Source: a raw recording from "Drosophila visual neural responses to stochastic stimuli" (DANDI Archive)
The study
The authors image neurons of the motion-detection circuit in the optic lobe of living fruit flies during visual stimulation, and change ion channel expression in single cell types to ask how the timing of excitatory and inhibitory inputs relates to the speed tuning of motion detection.

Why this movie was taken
It is one of many recordings, here from a female control fly (Mi1_ArcLD, no manipulation listed); other flies express the sodium channel NaChBac in Mi1. Mi1 neurons, excitatory medulla inputs to T4 cells, carry the voltage indicator ArcLight, which dims slightly on depolarisation. One grey panel shows two-photon fluorescence (930 nm excitation). Four raw frames are averaged per movie frame, about 0.31 s apart at the stated 13 Hz (the series header says 3 Hz, taken to be an error). The clip covers 0 to 59.69 s, an excerpt of raw frames 5853-6632 of 8497. Stimulus content and times, and scale, are not recorded. Voltage signals may be too small to see; averaging and 1 px smoothing blur fast changes. Contrast is fixed. Frames appear already motion-corrected, so black margins and jumps can occur; horizontal stripes or uniform flicker are probably stray stimulus light. The picture may be rotated or mirrored.

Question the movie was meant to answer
How does the membrane voltage of unmanipulated Mi1 neurons change over time during visual stimulation?

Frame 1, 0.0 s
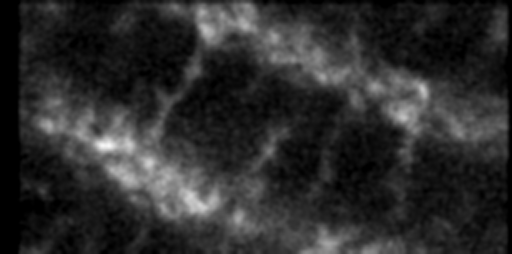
Mi1 neurons repeat once per visual column across the medulla. Each sends a neurite through the neuropil and branches in set layers, known from other work to be M1, M5 and M9-M10. Here ArcLight in Mi1 membranes outlines two oblique bands of terminals, joined by thin neurites crossing the sparsely labelled layers between them. The two bands are probably two of those arbor layers, perhaps M5 and M9-M10, but this frame cannot say which. Only some neurites appear continuous, as expected when a thin optical plane cuts columns at an angle.

In the normal circuit, light increments hyperpolarise L1, which reduces its inhibitory glutamate release onto Mi1 in M1 and M5. Mi1 then depolarises, although GABAergic inhibition through parallel pathways also shapes this ON response [PMC6845231]. Mi1 releases acetylcholine onto T4 dendrites in M10. T4 compares this excitation with differently timed inputs from neighbouring columns, so Mi1's voltage time course helps set speed tuning. This control fly provides the unmanipulated kinetics for comparison with NaChBac-expressing Mi1.

The arbors look intact and well labelled. Their bright patches most likely reflect densely packed membrane and uneven indicator expression, rather than more hyperpolarised sites. A single frame cannot give voltage: depolarisation should appear as slight dimming of the same arbors over time, and the stimulus state is unknown.

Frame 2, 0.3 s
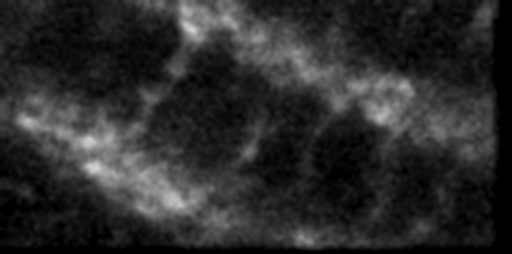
The fly's brain is probably out of its usual position and moving as the clip begins, so the thin optical section is changing level. Both terminal bands and the neurites between them jump together by nearly half the width of one columnar arbor, with no sign of cells rearranging. That jump matches the width of the blank margin it removes, so the slide comes largely from frame alignment; how far the brain itself moved in this 0.3 s cannot be read.

The Mi1 membranes also blur, as expected of movement in depth, and the section now cuts slightly different parts of the same columns. One neurite runs more continuously down from the upper band, while another looks fainter along its upper stretch. In the lower band, a bright terminal patch dims while its close neighbour brightens. Pumping of the gut or muscle activity could displace a living fly's brain this quickly.

Opposite changes this large and this close together argue against depolarisation, which should dim ArcLight only slightly. No Mi1 voltage response can be read from this step; that needs the same membrane followed while the brain is still.

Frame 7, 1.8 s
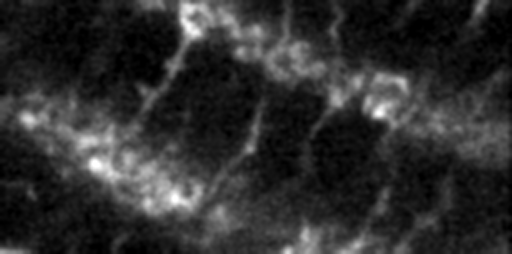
The fly's brain seems to settle after the earlier movement, so the same Mi1 arbors now stay put long enough to be resolved. The two bands sharpen most by about 1.2 s and then change little, as the blank margins recede. Neurites toward the lower band appear first, then those beyond the upper band. One neurite below the upper band fades and returns by 1.5 s, fitting a passing depth shift rather than growth, which would be far slower.

Mi1 branches in the upper band form rings around unlabelled centres. Other columnar axons, perhaps L1 terminals, probably fill these. Neurites on both sides of this band support M5, the middle arbor layer. The other band could be M1 or M9-M10, so the earlier pairing is less certain.

Membranes brighten while the gaps between them darken, which points to reduced motion blur and better focus, not hyperpolarisation. Mi1 voltage remains unreadable here, but the steadier arbors now offer a better baseline.

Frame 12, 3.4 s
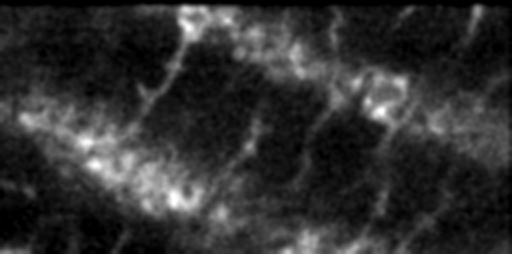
The fly's brain has stopped shifting sideways but probably still drifts slowly in depth, so the optical section moves through the Mi1 columns. In the upper band, one Mi1 arbor loses its ring outline by about 2.5 s, and the neurite above it fades out of view. Over the same period, a neurite comes into view below the intact ring farther along the band, and its neighbour can be followed farther toward the lower band. Losses and gains side by side fit tilted neurites crossing a thin plane; growth or retraction would be slower and would not pair up this way.

In the lower band, one bright terminal patch dims by 2.5 s and only partly recovers, while the adjacent patch brightens slightly. Depolarisation could contribute to the dimming, but the simpler reading is a changed slice through dense membrane. The steadier baseline suggested earlier therefore holds only for some arbors, such as the intact ring and the thick neurite at the opposite end of the upper band.

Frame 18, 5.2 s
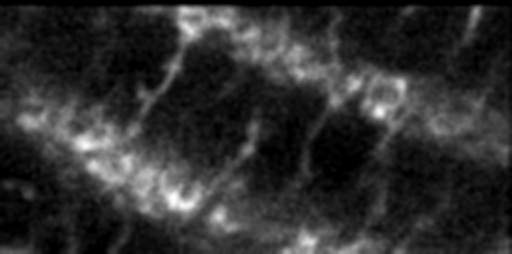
The Mi1 columns hold their arrangement, with no coordinated brightness change that would suggest a voltage response. In other work, Mi1 signals with graded potentials that spread passively along its neurite. A real depolarisation should therefore dim ArcLight in an arbor, its neurite and the same cell's other arbors together, within fractions of a second.

Instead, nearby segments change independently. A neurite crossing the upper band beyond the ring-shaped arbor comes into view by about 4.0 s and weakens by 4.9 s. The segment below that ring fades by 5.2 s, while the neurite reaching the lower band near the cup-shaped terminal becomes easier to follow. Small residual depth movements of the brain explain this best.

The ring, the thick neurite with its short side twig, and the cup-shaped terminal persist. The cup probably wraps an unlabelled columnar partner. These offer the best membrane for measuring voltage, though a dimming of a few percent could still be hidden in the flicker.

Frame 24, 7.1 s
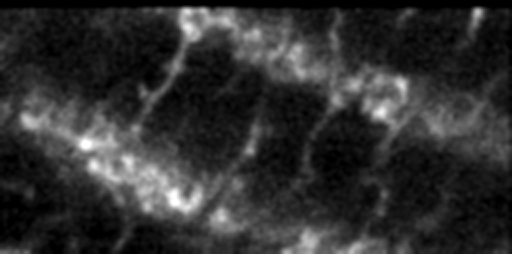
The Mi1 neurons show no voltage response that can be told from flicker: the ring-shaped arbor, the neurite beside it and the thick twig-bearing neurite stay similarly bright throughout. A small or brief depolarisation could still be hidden, because ArcLight dims only slightly and four raw frames are averaged. The neurite segment below the ring, described earlier as fading, remains visible and only fluctuates, so that fade was probably a passing change in the optical slice.

A thin neurite continues past the far side of the lower band, clearest at 6.5 s and still present at 7.1 s. Mi1 is known to end in M9-M10, while a fibre runs outward from M1 to its cell body, so this neurite alone could suggest that the lower band is M1. The layout points the other way. Other control flies in this dataset show, along a similar oblique axis, a very bright band that is probably M1, then a ring-bearing band with neurites on both sides, then a terminal band. The upper band matches the ring-bearing one, probably M5, and the lower band then fits M9-M10, where Mi1 excites T4, although here it is brighter than in those controls. The fibre beyond it could be another labelled process. Because the picture may be rotated, the layer names remain tentative.

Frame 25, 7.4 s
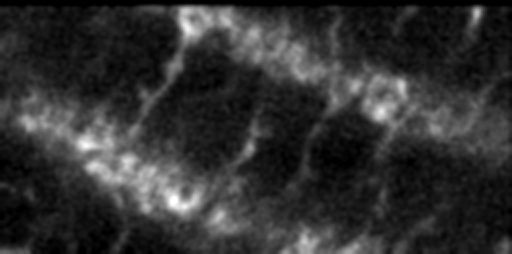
The Mi1 arbors keep their layout and show no shared dimming that would mark depolarisation. The intact ring and the thick twig-bearing neurite stay about as bright as before, so any voltage change is still within flicker.

The small changes are local to the lower band. The cup-shaped terminal still has its brightest membrane on one side, but a faint rim now nearly closes around its dark centre. Nearby, a compact bright patch spreads into a longer, dimmer one. Neighbouring membrane changing shape differently within 0.3 s fits a slightly different optical slice or noise, not remodelling or a graded potential spreading through the cell.

The more complete rim, if it persists, would support the idea that Mi1 branches surround an unlabelled process here, as in the upper band. If the lower band is M9-M10, that process could be a T4 dendrite or one of the many axons that electron microscopy shows passing through M10 [PMC5435463]. However, ring shape alone cannot identify the partner or the layer.

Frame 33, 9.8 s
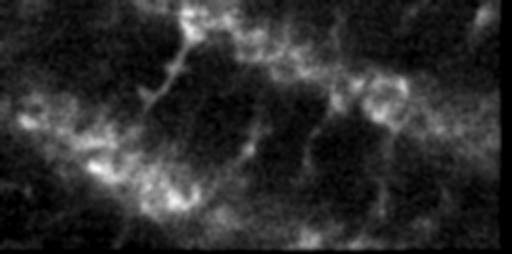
The fly's brain has probably moved again, both sideways and in depth, so the optical section now cuts the Mi1 columns at a different level. All structures blur for one frame at 8.0 s, and the registration margins have jumped by 8.3 s while the arbors stay aligned; the slice then changes more gradually. The thick neurite loses its stretch nearest the lower band by 9.5 s, yet its upper part and twig remain in view. The terminal just past the cup fades, and so does the thin fibre beyond the lower band. Below the ring, a slanting stretch of neurite drops out while a steeper stretch comes into view.

The ring and lower band dim by about 7% and the cup by about 14%, while the gaps show no matching loss. Depolarisation could dim membranes, but it should not erase one stretch of a neurite or blur the rest, so no Mi1 voltage response can be read here.

The nearly closed rim seen around the cup at 7.4 s did not last: the cup is open again by 8.3 s. However, a terminal farther along the lower band shows a dark centre at 9.5 and 9.8 s, so Mi1 branches may still wrap unlabelled processes there.

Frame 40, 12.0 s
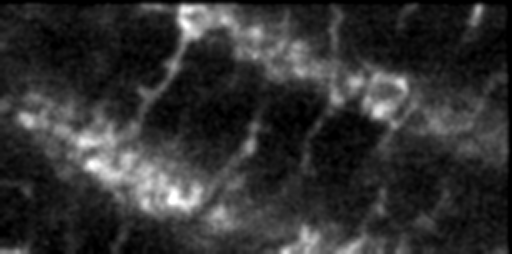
The fly's brain has probably drifted back toward its earlier depth and steadied, bringing hidden parts of the same Mi1 columns back into the optical section. The thick neurite regains its link to the lower band by about 10.5 s. Below the ring-shaped arbor, the steep stretch of neurite gives way again to a slanting one by 11.1-11.4 s, and the neurite reaching the lower band beside the cup becomes traceable. This reversal within seconds supports tilted neurites crossing a thin plane, not remodelling.

Mi1 membranes also look brighter and crisper, including the ring around its unlabelled centre. Hyperpolarisation would brighten ArcLight but would not sharpen thin neurites or restore missing stretches, so a return to focus explains this better. No voltage response can be separated from it.

The cup stays open. A short fibre beyond the lower band persists, so its earlier fading was only partial, but no continuous link to the band is visible. It could be a separate labelled process and does not settle which layer the band is.

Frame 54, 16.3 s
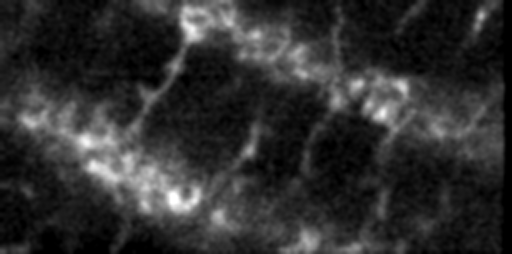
The Mi1 columns keep their arrangement until the fly's brain shifts again at about 16.0 s, nearly 8 s after the previous shift, and the optical section samples a slightly different depth. By 16.3 s the registration margin has moved, and two terminals at the far end of the lower band are dimmer, whereas the cup's dark centre is sharper. The ring and the thick twig-bearing neurite stay about as bright, so no shared dimming points to depolarisation; a change of a few percent could still be hidden.

Below the ring, the slanting neurite now bends into a steeper stretch that leads toward the lower band, most clearly at 14.2 and 16.3 s. The two stretches are therefore probably one bent process sampled at different depths.

The upper-band arbors between the thick neurite and the ring also resolve into small loops around dark centres. This supports Mi1 branches surrounding unlabelled columnar processes in several columns, although their identity remains unknown.

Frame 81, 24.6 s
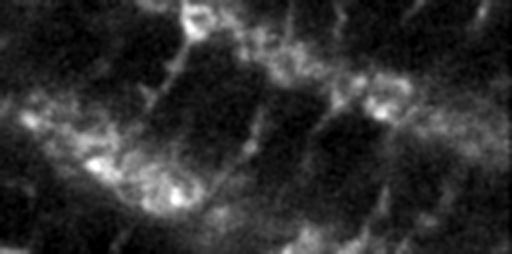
The fly's brain probably moves out of place and back twice, at about 16.0-18.5 s and 22.5-24.6 s, each time carrying the Mi1 columns through the optical section. At 24.0 s the thick neurite has lost its link to the lower band and the cup its clear dark centre; by 24.6 s the cup is still a compact bright patch in mottled membrane, while the arbor at the thick neurite's other end is a sharp ring. Such mixed gains and losses fit a changed slice, not voltage or remodelling.

Mi1 membranes do dim together, most near 17 and 24 s, by several percent in both bands, as depolarisation would predict. However, the ring's rim and thin neurites blur at the same time, the cup loses more than its neighbours, and the registration margins shift with each episode. Brain motion is the simpler cause; a small voltage change underneath cannot be excluded.

Beyond the upper band, a neurite that had faded in the first seconds is clear again by 24.6 s and meets an arbor there. With neurites on both sides in several columns, the upper band looks more like a middle layer, probably M5, than terminal M9-M10.

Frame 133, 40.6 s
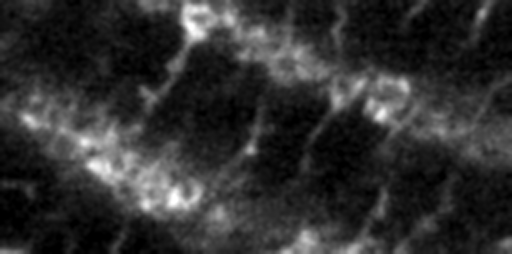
The fly's brain probably moves through the optical section in recurring bouts without lasting displacement, because the same Mi1 structures keep returning. After steady, sharp arbors from about 25 to 28.6 s, the tissue shifts and blurs from about 29 to 31.5 s and again from about 36 to 39 s. With the earlier shifts near 8, 16 and 22.5 s, bouts begin about 6.5 to 8 s apart. Muscle or gut activity could pace this, or movements triggered by a repeating stimulus; nothing here reports which.

The cup has its dark centre again by 25.5 s, largely loses it at 38.8 s and recovers it by 39.7 s, so each collapse is a passing change of slice. In both bouts the ring and both bands dim by roughly 6-10% and thin neurites fade, then sharpen at about their earlier brightness. That pairing again favours motion over depolarisation. Mi1 shows no lasting voltage shift or obvious loss of indicator signal, though small transients stay unreadable.

Beside the ring, a neurite from beyond the upper band meets an arbor at 33.5 s, directly opposite a neurite bending away from the other side. They are probably one Mi1 process passing through and branching there, which strengthens the M5 reading.

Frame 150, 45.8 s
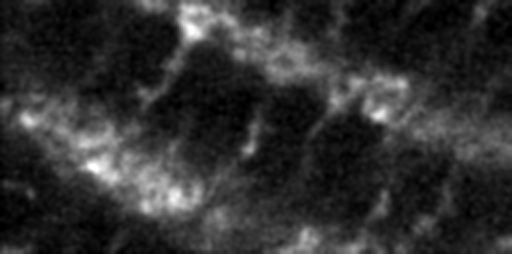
The Mi1 neurites appear to cross the upper band rather than end in it. At 42.5 s, a thin neurite beside the ring-shaped arbor can be followed along the ring's flank and out to a brighter segment well beyond the band. Mi1 ends in M9-M10, so a through-running process is expected in a middle layer. This continuity strengthens the M5 reading, although two overlapping neurites could look like one.

The fly's brain then probably moves again, at about 44.0-45.5 s, some 7 s after the previous bout. At 44.0 s Mi1 membranes dim together, but the ring's dark centre fills in and thin neurites blur, which depolarisation would not cause. The ring reopens by 44.3 s, though the arbors stay dimmer and softer for about another second. The neurite at its flank is only partly visible at 45.8 s. The bent neurite's lower stretch and the fibres beyond the lower band stay faint, and the cup's centre is less distinct. This uneven recovery fits a slightly different optical slice, so any small Mi1 voltage change remains unreadable.

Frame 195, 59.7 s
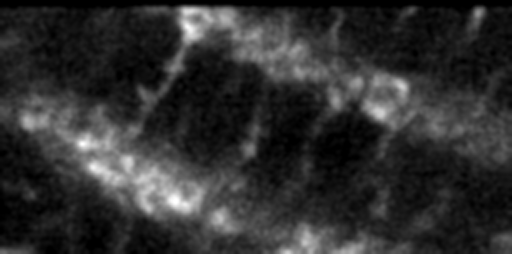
The fly's brain probably makes its largest sideways excursion of the clip from about 50 to 54 s, some 6 s after the previous one began. It is farthest out at 51.7-52.6 s, by up to about a third of the ring-shaped arbor's width. The ring dims by about 10% and thin neurites blur, then both recover as the brain returns. From about 54 s the arbors stay sharp for some 5 s, and by 59.7 s they soften again: the lower stretches beside the cup and below the ring's flank fade, while the thick neurite still reaches the lower band. That mixture again fits a small depth change.

The Mi1 neurons again look like through-running columns that branch as they cross the upper band. The neurite at the ring's flank sharpens from 54.5 s and, by 55.4-56.0 s, can be followed past the ring almost to the brighter stretch nearer the lower band. One column farther along, another thin neurite enters from beyond the band and curves into the arbor there. A second column with this layout strengthens the M5 reading, though overlapping cells remain possible.

Mi1 shows no shared, sharp-focus dimming that would mark depolarisation. Its voltage time course would probably need motion-screened traces averaged over known stimulus repeats.

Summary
Mi1 neurons repeat once per medulla column. In the known circuit, light increments relieve L1's glutamatergic inhibition, with GABAergic pathways contributing [PMC6845231], so Mi1 depolarises and excites T4 in M10, and Mi1's voltage timing shapes speed tuning. Here ArcLight outlines Mi1 arbors in two layers joined by thin neurites. The upper band is probably M5, because neurites appear on both sides and seem to pass through it (24.6, 33.5, 42.5 and 55.4-56.0 s). The lower band is more likely M9-M10 than M1, judging from the order of bands in other control flies of this dataset, but the picture may be rotated.

The main visible change was probably repeated brain movement. The arbors sharpened by 1.2 s, then shifted and blurred in seven bouts beginning near 8, 16, 22.5, 29, 36-37, 44 and 50 s, roughly every 7 s and each lasting about 2-4 s. The thick neurite lost its link to the lower band by 9.5 s, regained it by about 10.5 s, lost it again at 24.0 s and had it by 25.5 s. The cup-shaped terminal lost and regained its dark centre over the same later bout, and again between 38.8 and 39.7 s. This reversibility fits tilted neurites crossing a thin optical section, not remodelling. The columns kept their arrangement and showed no obvious lasting loss of ArcLight signal.

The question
The movie does not answer it. No Mi1 depolarisation or hyperpolarisation can be identified, and without stimulus times no change can be called a response. Mi1 membranes dimmed together in every bout, by about 6-8% in the ring and both bands and about 16% in the cup. Thin neurites blurred, the registered position shifted and the gaps showed no matching loss, so motion is the simpler cause. A voltage change hidden under each bout cannot be excluded. Between bouts, the ring and lower band varied by only 2-3% from frame to frame, with no shared dimming in sharp focus; changes smaller than about 5% in one frame could be missed. The ring and thick neurite differ by less than about 10% between 3.4 s and the last seconds, in opposite directions, which argues only against a large lasting voltage shift. The movie does not show that Mi1 was silent.

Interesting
1. Mi1 branches form rings around unlabelled centres (clear at 3.4, 24.6 and 59.7 s). In M5 they may wrap a columnar partner such as an L1 terminal, bringing input close to Mi1 membrane. The rings are clear; the partner is a guess. Label L1 and Mi1 in different colours, or compare with connectome reconstructions.

2. The thick neurite carries a short side twig between the layers (3.4-59.7 s). It could hold synapses outside the main arbors, or be a sparse developmental variant. I am confident it persists, but not that it is synaptic. Map pre- and postsynaptic markers in single Mi1 cells across columns and flies.

3. The brain probably shifts almost rhythmically: bouts begin 6-8 s apart, and image sharpness recurs with a period of about 7.3 s. Five other flies checked showed no comparable rhythm. Muscle or gut activity could pace it, or the fly could be moving in response to a repeating stimulus, in which case motion would mimic a visual response. Confidence is good that the bouts recur, low for their cause. Film the fly during imaging, align the bouts to the stimulus log, and add a voltage-insensitive membrane marker.

